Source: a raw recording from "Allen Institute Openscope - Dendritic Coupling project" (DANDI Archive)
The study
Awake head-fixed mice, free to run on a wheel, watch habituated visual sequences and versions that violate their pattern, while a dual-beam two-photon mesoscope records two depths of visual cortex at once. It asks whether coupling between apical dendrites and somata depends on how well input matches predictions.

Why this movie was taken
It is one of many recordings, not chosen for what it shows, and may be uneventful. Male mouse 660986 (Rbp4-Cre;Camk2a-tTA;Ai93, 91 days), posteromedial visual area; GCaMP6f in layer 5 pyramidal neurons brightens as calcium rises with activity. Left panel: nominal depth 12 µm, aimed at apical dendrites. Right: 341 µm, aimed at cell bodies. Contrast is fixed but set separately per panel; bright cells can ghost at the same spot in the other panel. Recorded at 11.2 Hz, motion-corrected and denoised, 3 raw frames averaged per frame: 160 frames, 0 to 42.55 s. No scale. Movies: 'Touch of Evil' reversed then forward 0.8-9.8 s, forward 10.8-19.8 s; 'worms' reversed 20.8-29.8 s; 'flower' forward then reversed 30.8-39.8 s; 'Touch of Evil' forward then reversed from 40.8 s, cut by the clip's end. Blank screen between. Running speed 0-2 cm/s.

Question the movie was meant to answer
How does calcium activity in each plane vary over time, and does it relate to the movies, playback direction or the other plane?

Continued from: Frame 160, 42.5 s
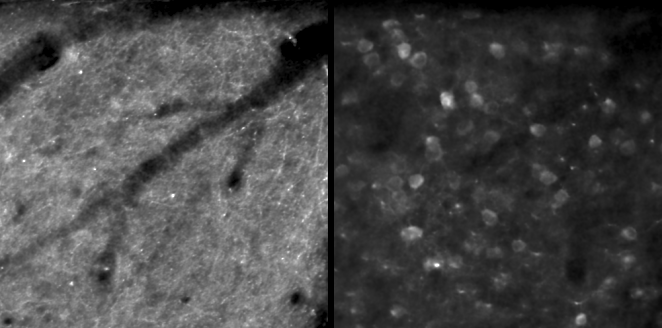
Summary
Layer 5 pyramidal neurons receive mainly basal input near the soma, and long-range feedback and local input on their apical tufts. From other work, back-propagating spikes and dendritic calcium spikes link the two compartments. Here two kinds of activity overlapped. A diffuse glow in both planes, probably many weakly active processes, rose over 1-2 s after each clip began and fell when the screen went blank. On top of it, single cells and tufts worked as brief, staggered events. Tuft branches filled together within a frame or two and mostly cleared within a second (2.1-3.2, 6.7-7.2 s), suggesting regenerative activity. Somata usually dimmed more slowly. Some fired without visible tuft recruitment, as at 6.2 s and 19.0-20.6 s. Discrete events were sparse at 10-16 s apart from a tuft event at 12.8-13.4 s, and somatic events predominated at 21-27 s. Activity then built into clusters at 27-28.6 s and, most broadly, at 31.0-33.7 s. It became sparse after about 35 s, broadened at 39 s, and continued as scattered bursts to the end.

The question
The movie answers this partly. Variation over time is clear, with the broadest events at 32.6-33.2 s. The movies do matter at population level: diffuse signal rose by about 6-14% within 1.5 s of the first four clip starts, more slowly in the tuft layer after the fifth, and fell by about 3-17% after all four ends. Alignment to the true ends gave a larger mean fall than almost any shifted alignment. The same mouse and one other showed onset rises too; a third mouse did not. Part of the agreement between planes may be crosstalk. Individual bursts were not reliably tied to clip starts, ends or presumed mid-clip switches.

Direction remains untested: rises followed both forward and reversed starts, and bursts and quiet periods occurred in both. Activity was also highest in the few stretches with wheel movement (1-2 cm/s at 6.4-8.5 and 25.5-34 s), which include the flower clip's strongest burst. Locomotion raises layer 5 tuft calcium in primary visual cortex [PMC6974354], so movement is a rival explanation, although bursts at 2.4, 5.4 and 39.3 s came at rest.

Coupling is supported by joint rises at 5.4, 31.0-31.3 and 39.3 s, and best by one soma whose two large bursts (7.5-8.6 and 38.8-39.9 s) both came with the same tuft branch. Bursts without visible tuft activity agree with reports that about 40% of somatic events fade before reaching the tuft [PMC6974354], but tufts may lie out of view. No branch was traced to a soma, and compact matching glows are ghosts.

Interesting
1. The upper-middle soma and a branch beside the upper-left vessel fired together twice, 31 s apart, once in each half of the recording, and the branch lit strongly at no other time (correlation 0.85). The other branches active in the two bursts differed. They may be one neuron, or two neurons sharing input. Tracing the trunk through a z-stack, or stimulating the soma alone, would decide.

2. Two apparently touching tuft branches above the main vessel had opposite time courses at 32.9 s. This could mean branch-specific dendritic events, but crossing branches of different neurons are more likely, because branch-specific events were under 3% of tuft transients in primary visual cortex [PMC6974354]. Sparse labelling with three-dimensional tracing, then faster imaging of both branches, would test this.

3. Isolated puncta in the tuft layer brightened about fivefold from 22.5 to 25 s and faded by about 31 s, and weakly again near 7 and 39.6 s beside tuft events. Fibre texture and older puncta stayed nearly constant, so local calcium in spines, boutons or beads is likelier than a depth shift, which is not excluded. A calcium-insensitive label, with frames matched to a z-stack, would decide.

